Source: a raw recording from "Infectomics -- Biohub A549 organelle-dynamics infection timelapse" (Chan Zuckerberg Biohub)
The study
Live A549 human lung adenocarcinoma cells carrying fluorescent reporters are imaged in 3D over time on Mantis, a combined label-free and light-sheet microscope, under three conditions: uninfected (no virus or vehicle), dengue virus at MOI 5 and Zika virus at MOI 5. With these markers, 81 fields were filmed per condition, one well each.

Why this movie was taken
It is one of the dengue fields (well B3), part of a systematic collection and not picked for what it shows. Left panel: fluorescence, green = CAAX-mScarlet (plasma membrane), magenta = H2B-IFP (nucleus). Right panel: label-free phase of the same field, one plane. No channel reports which cells are infected. There are 11 frames, 120 min apart, 5 to 25 h after infection (taking the archive's 'hours post perturbation' as the first frame); 0.260 µm per pixel. Fluorescence is a projection that may not span the cells' whole depth, reduced in size, gamma 0.7, fixed contrast; the brightest parts can saturate. Bleaching, drift and focus are uncorrected. Fields of one well can overlap, so they are not independent replicates.

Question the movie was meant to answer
What, if anything, changes in the cells' membranes, nuclei and label-free appearance over this period after dengue virus was added?

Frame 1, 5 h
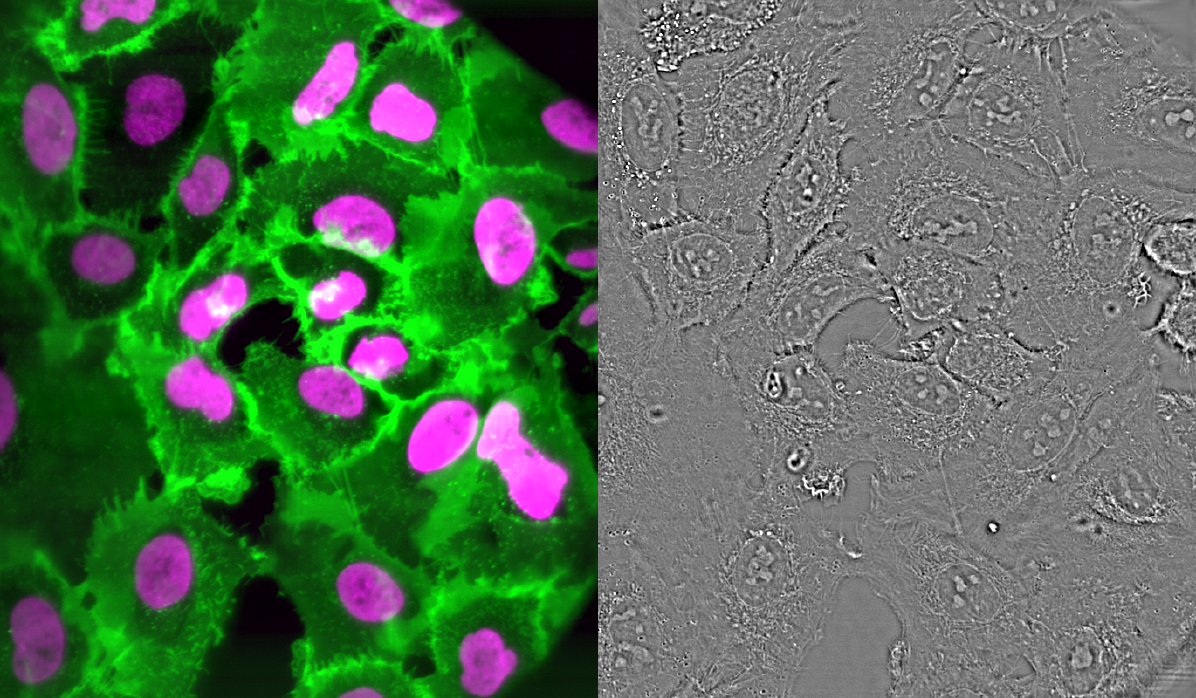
These A549 cells, an epithelial line from a lung adenocarcinoma, form a nearly closed sheet, spreading flat and gripping one another at their edges. CAAX-mScarlet, held in the membrane by a lipid tail, is strongest along contacts and fringes of fine protrusions, where membrane overlaps or folds. In a few cells it is also bright beside or over the nucleus, probably from Golgi or recycling membranes, though the projection could add overlying surface membrane. H2B-IFP marks chromatin, and the unlabelled phase view adds nucleoli and perinuclear granules, likely vesicles, lipid droplets and mitochondria.

From other work, dengue enters by endocytosis, fuses in acidic endosomes and replicates its RNA on remodelled ER, with progeny usually released from about half a day onward. Neither reporter labels the ER or virus, so the movie can reveal only downstream effects on cell shape, adhesion, division or survival.

At 5 h most cells look healthy: they are well spread, with smooth oval nuclei and distinct nucleoli. Some nuclei are indented or lobed, which is common in this aneuploid line. A few rounded, refractile cells at the margins may be dividing, dying or loosely attached. Gaps in the sheet probably reflect incomplete confluence, and none of this identifies infected cells.

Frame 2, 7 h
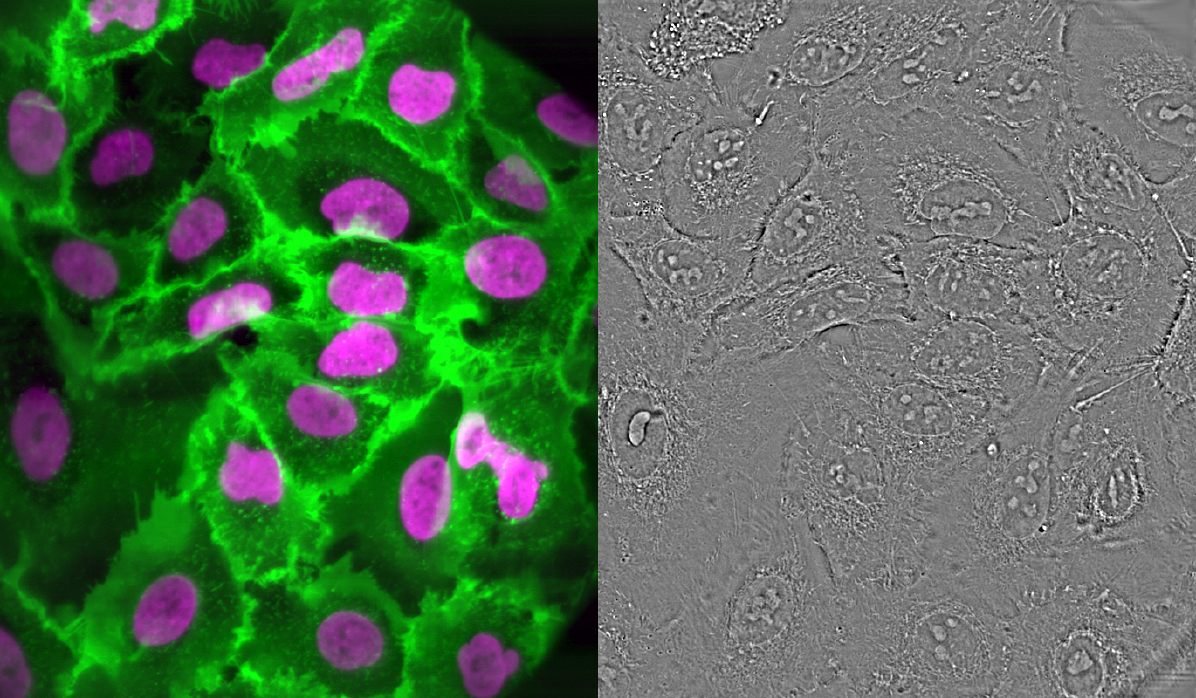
The sheet is closing its gaps: cells bordering the central and lower openings have spread and crawled into them, leaving only a small hole beside one elongated cell. Closure is probably driven by actin-based protrusion at free edges, with new contacts forming where neighbours meet. Some of the CAAX-rich borders are now broad, fringed bands, consistent with overlapping membranes.

The two compact central cells have flattened. Their nuclei are wider and more evenly labelled, and phase shows clear nucleoli, so these cells are alive and spreading. They may be recently divided sisters, but no division was seen. Lower H2B brightness in several nuclei could reflect flattening, bleaching or focus rather than chromatin loss.

The lobed nucleus on the right is now narrowed into lobes joined by a thin bridge, and phase shows folds there. Squeezing, an earlier segregation error or early damage could each explain it. Overall, the cells remain motile and adherent, with no widespread injury, though this cannot exclude dengue entry or early replication.

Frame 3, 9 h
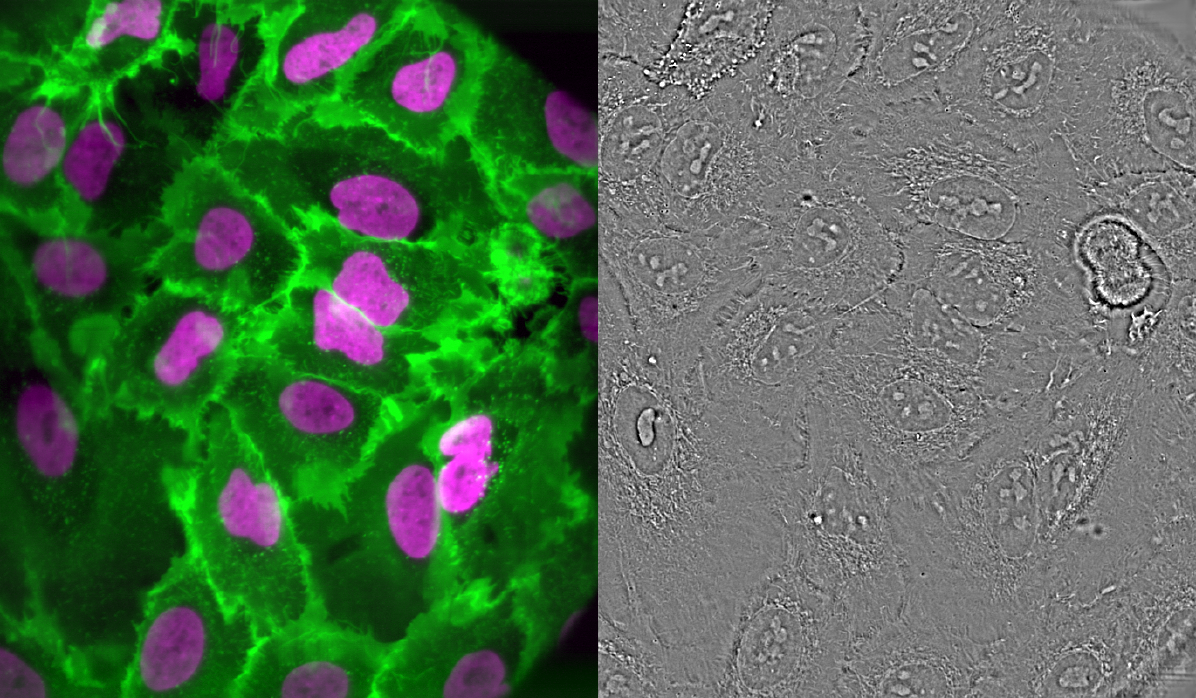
One cell on the right has left its flat interphase state and is probably finishing mitosis. At 7 h it was well spread with a smooth nucleus, and now phase shows a rounded, refractile, two-lobed body pinched at the middle, as in cytokinesis. Its CAAX signal is concentrated over the rounded surface, and a gap has opened beside it as the cell drew in. Its H2B signal is very weak, perhaps because the chromatin lies above the projected depth, so chromosome segregation is not confirmed and early death remains possible.

The two central cells now press their nuclei against a straight, CAAX-rich contact, probably deformed by crowding. The gap beside the elongated cell has closed. The lobed nucleus has lost its thin bridge and its lobes lie together again, which favours reversible squeezing over progressive fragmentation. At the upper left, a granular cell extends long membrane fibres over its neighbours, either protrusions or retraction fibres. No sheet-wide injury is visible.

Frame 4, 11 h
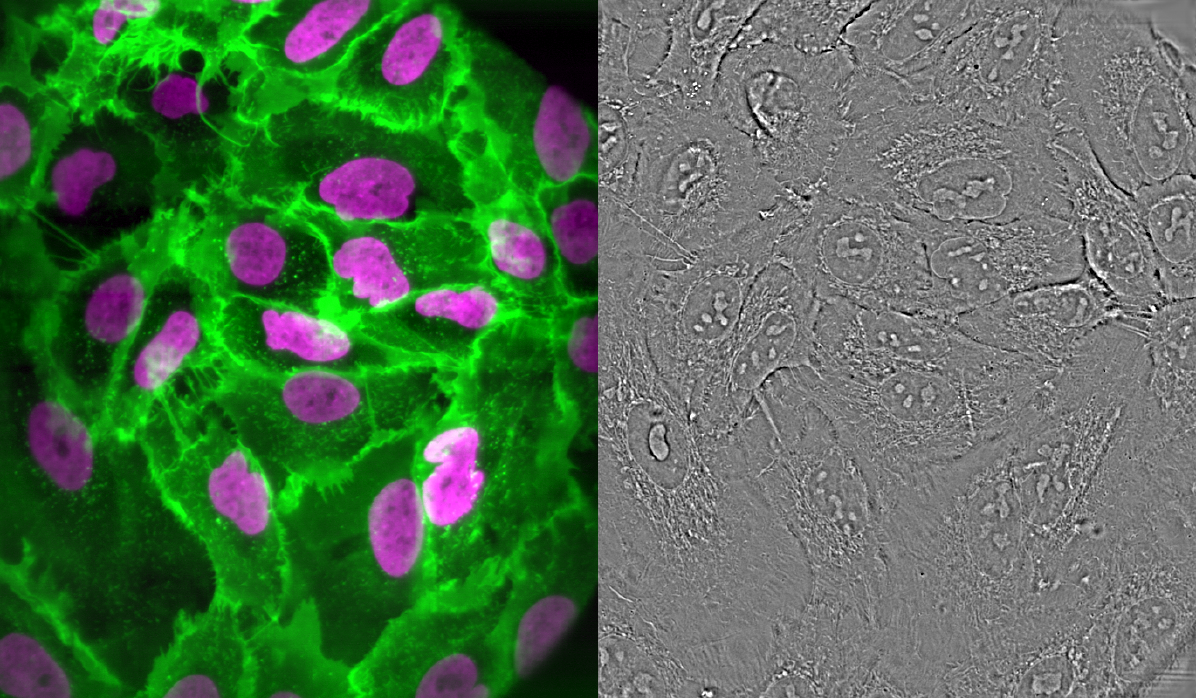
The dividing cell has completed mitosis. In place of the rounded, pinched body, two smaller cells now lie side by side, each with a compact, H2B-bright nucleus and nucleoli visible in phase, so chromatin has decondensed and the nuclei have re-formed. This supports cytokinesis over death at 9 h, and the weak H2B then was probably chromatin out of the projected depth. The daughters are elongating and re-spreading, though their edges remain sharp and refractile, and fine fibres tether them to neighbours.

The central pair has slid apart: their nuclei no longer press on a shared straight contact, and a CAAX-rich patch, probably folded or overlapping membrane, lies between them. Both nuclei stay notched, so their deformation has not simply relaxed. Cells on the left have also moved closer to the elongated cell, which trails fine fibres.

Near the top, one nucleus has acquired a strong crescent in phase, perhaps a fold or indentation. The lobed nucleus remains cleft but intact. Division and migration continue without widespread injury, which does not reveal who is infected.

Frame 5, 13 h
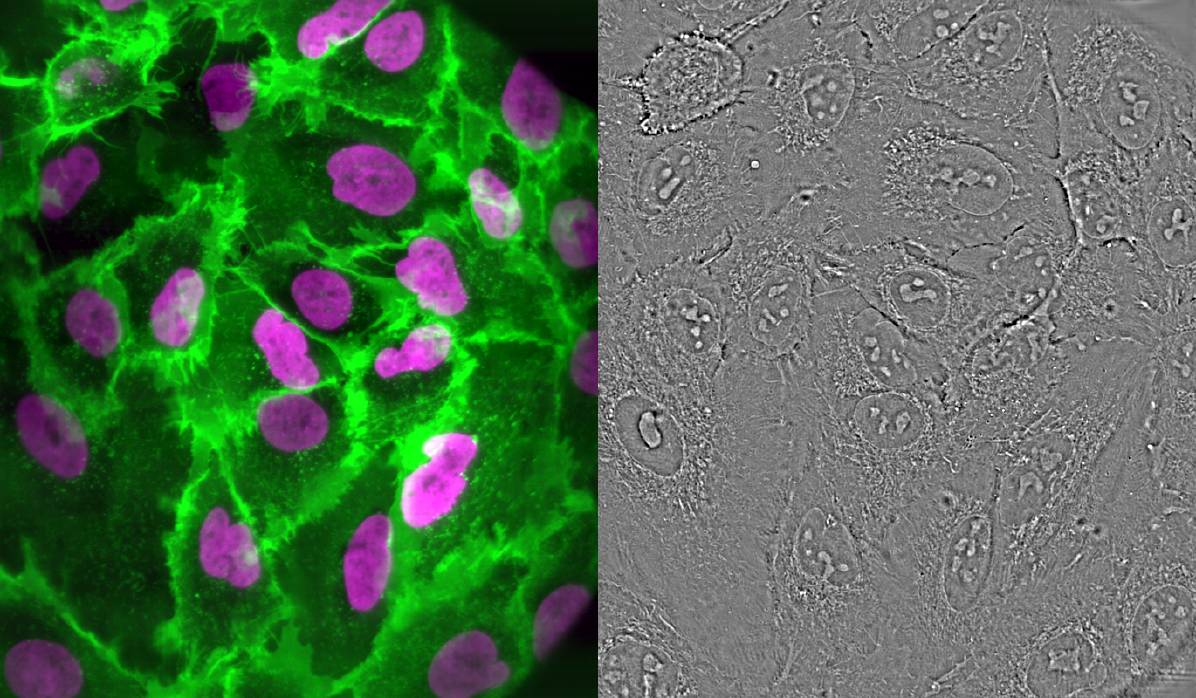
The sheet is rearranging by neighbour exchange. A round-nucleated cell has moved in between the central pair, and its CAAX-lined borders now separate their nuclei. One of the pair has turned its long nucleus and lies against the oval nucleus below. Such mixing probably reflects crawling and contact remodelling, since A549 junctions are fairly loose.

The two daughters have moved apart and are losing their refractile edges, the lower one more fully as it spreads. Its nucleus is now pinched into a small lobe joined by a neck, probably from crowding, though a chromosome segregation error could also do this. The formerly elongated cell has broadened and lost its trailing fibres.

At the upper left, a granular cell has come into view, contracted and sharply outlined, with faint H2B under strong CAAX. Mitotic entry, detachment and early death all remain possible. The crescent-marked nucleus nearby is smooth again, so that deformation was transient. The persistently lobed nucleus stays cleft. No widespread damage has appeared.

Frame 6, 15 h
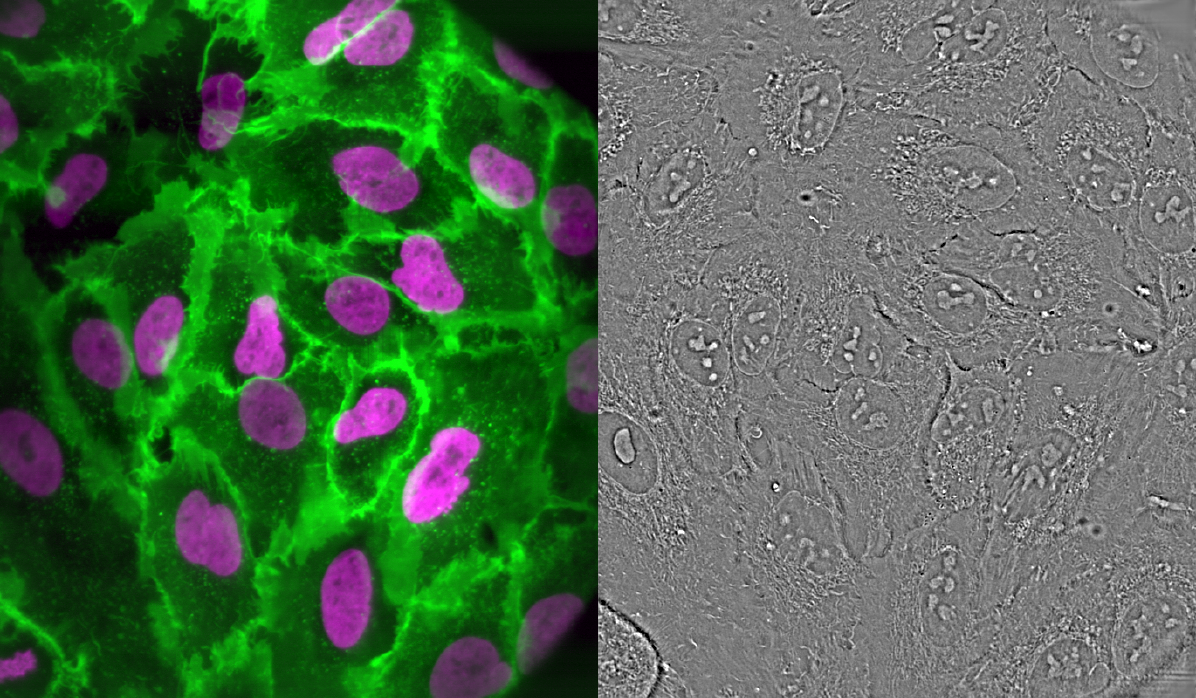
A cell at the lower-left edge has entered mitosis. Its nucleus was a smooth interphase oval at 13 h. Now H2B is condensed into a short, ragged bar, and phase shows a rounded, sharply outlined body, as expected of chromosomes aligning on a metaphase plate. The cell is cut off by the field, so its outcome is unknown, but cells here are still cycling 15 h after dengue was added.

The upper daughter from the earlier division has flattened, with a broader nucleus and no refractile rim. The lower one has instead drawn into a compact cell enclosed by a CAAX-rich border and has moved downward. The neck in its nucleus has widened, favouring deformation over a segregation error.

In the centre, the long nucleus has turned upright and tapered, still pressed against the oval one, while the round-nucleated cell moved on to the right. The contracted granular cell at the upper left is no longer there. It may have spread or left the field, so its death cannot be inferred. Injury remains absent across the sheet.

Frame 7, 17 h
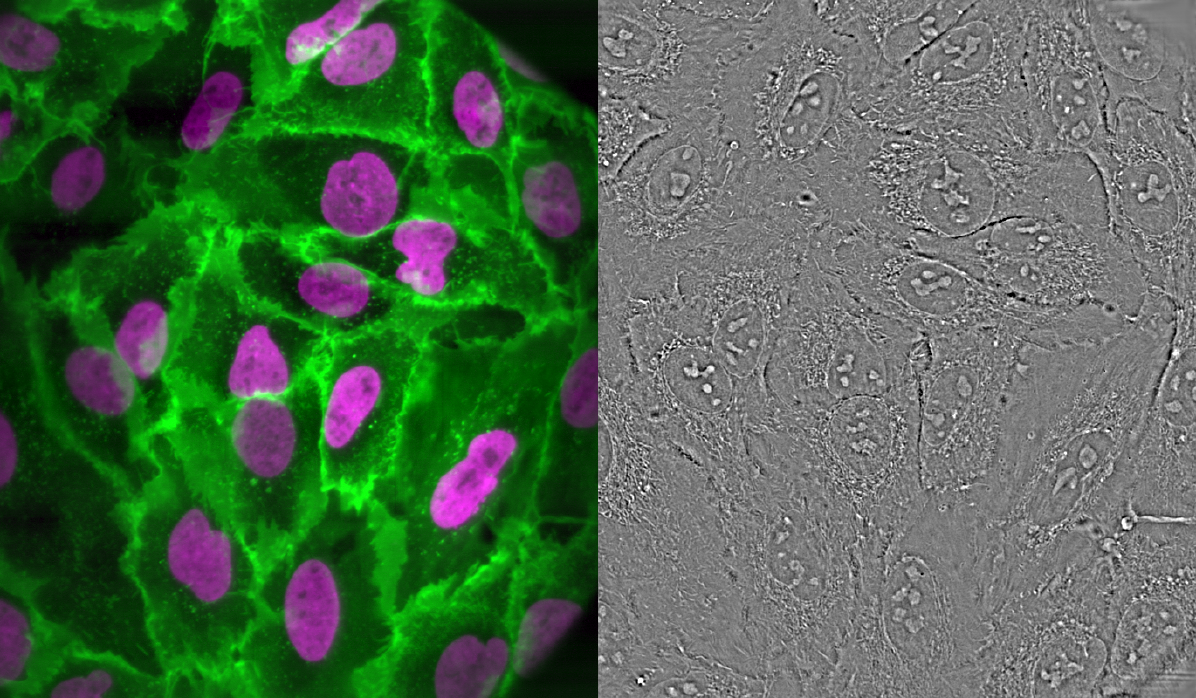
The dividing cell at the lower-left edge has probably completed mitosis. Its condensed plate and rounded body are gone, and two interphase-like nuclei lie where there was only the metaphase figure. Their separation was missed between frames and both are cut off by the field, so their parentage is likely rather than proven.

The lower daughter of the earlier division has re-spread, its rounded outline opening into a broader, angular cell with a fringed lower edge. Its nucleus is now a smooth, neckless oval, further evidence that the pinch was reversible deformation. The upper daughter has crawled about 18 µm further from the centre and keeps a smooth oval nucleus, so both products of that division look healthy.

The upper cell of the central pair shows the reverse: its already notched nucleus has narrowed into unequal lobes at a waist. The cell lies between CAAX-rich borders with sharp phase edges, so squeezing is plausible, perhaps while migrating. Its former partner's tapered nucleus has shortened and widened, its base flattened against the oval nucleus at a CAAX-rich contact. The sheet remains intact, with distinct nucleoli and no clear dengue-specific injury.

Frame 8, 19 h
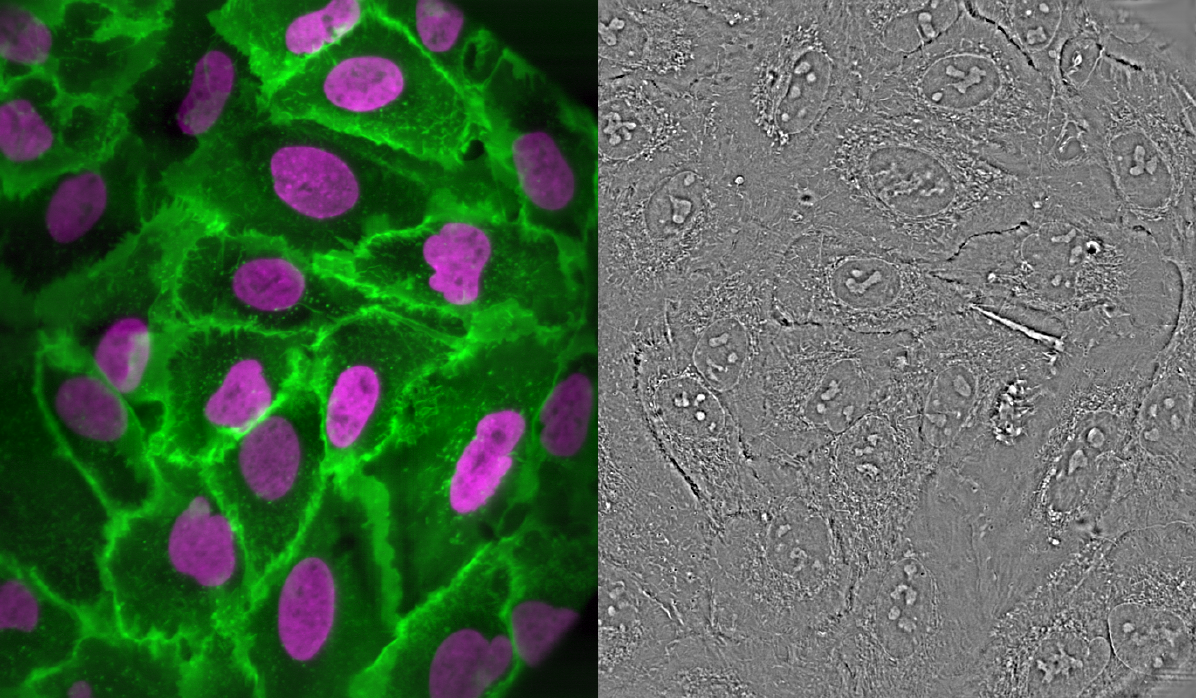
The sheet keeps remodelling its contacts, and several deformed nuclei are relaxing as their neighbours shift. In the upper cell of the original central pair, the nucleus has widened at its waist, though its outline stays scalloped, which supports squeezing over progressive fragmentation. The round-nucleated cell beside it has slid away, leaving a CAAX-rich overlap between them. Most of the opening below has closed as the surrounding cells spread. A bright phase spike there is probably a raised or retracting edge. The persistently lobed nucleus on the right remains cleft, though its cell is flat and its nucleoli are clear.

Near the top, the notched nucleus has become a smooth oval, with coarser H2B speckling and a mottled phase interior in place of discrete nucleoli. This could be early chromatin condensation before mitosis, but a focus change is possible. In the centre, the formerly tapered nucleus has tilted but still flattens against its neighbour at a CAAX-rich contact.

A spiky clump has appeared in phase beside the lower daughter. It lacks H2B but coincides with a tangle of CAAX-labelled folds, so it is probably ruffled membrane at a cell edge rather than a dying cell. The cells around it remain spread.

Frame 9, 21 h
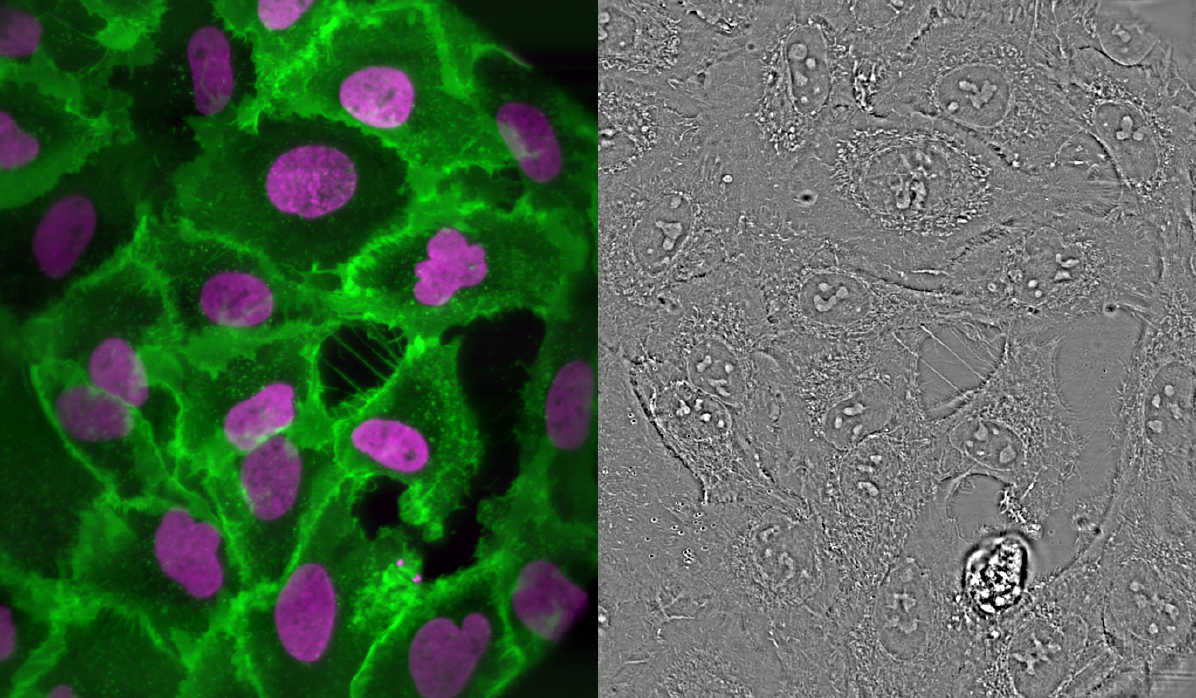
The cell with the persistently lobed nucleus has probably died and detached from the sheet. At 19 h it was flat, with its cleft nucleus and nucleoli intact. That nucleus is now gone, bare substrate lies where the cell had spread, and at the lower edge of the opening phase shows a shrunken, intensely granular body. Crumpled, CAAX-rich membrane and two tiny H2B specks there suggest apoptotic shrinkage and chromatin fragmentation. A rounded mitotic cell with chromatin outside the projected depth is less likely. Its nucleus had been misshapen since 5 h, so pre-existing chromosome damage could have contributed. A single loss cannot be attributed to dengue, since some A549 cells die without virus.

The lower daughter of the 9 h division, a neighbour of the lost cell, has drawn in and turned but keeps clear nucleoli. Taut retraction fibres cross a second gap beside it, showing that it stayed anchored as contacts gave way.

In the upper cell of the central pair, the nucleus is now more deeply lobed, so the relaxation noted at 19 h did not last. The speckled nucleus near the top remains intact and coarser, so late G2 or prophase remains possible. Elsewhere the sheet looks healthy.

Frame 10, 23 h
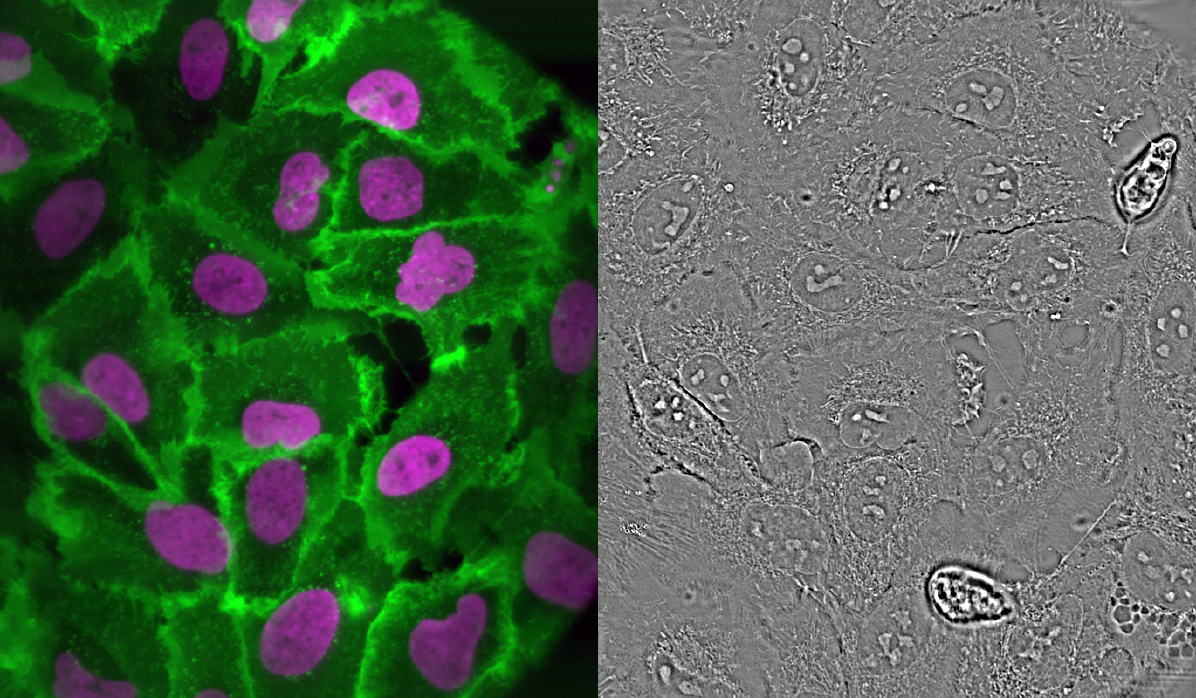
The speckled nucleus near the top was indeed preparing to divide. In its place lie two smaller nuclei, one rounded and one waisted, separated by a new CAAX-lined border. Nucleoli have re-formed and both cells are already flat, so mitosis, missed between frames, took under two hours.

A second cell has probably died by apoptosis, at the upper right. Its smooth oval nucleus has broken into several round H2B-bright beads, and phase shows a shrunken, granular body tethered by a fibre beside a new gap. The first corpse persists near where it fell, while the lower daughter of the 9 h division and other neighbours have spread over most of the bare substrate, repairing the sheet.

At the lower right, clustered round vesicles now lie beside a nucleus, either vacuoles or overlying blebs. A cell at the left has contracted into a spindle with sharp edges. Two deaths in four hours would fit dengue injury, but this field alone cannot establish it.

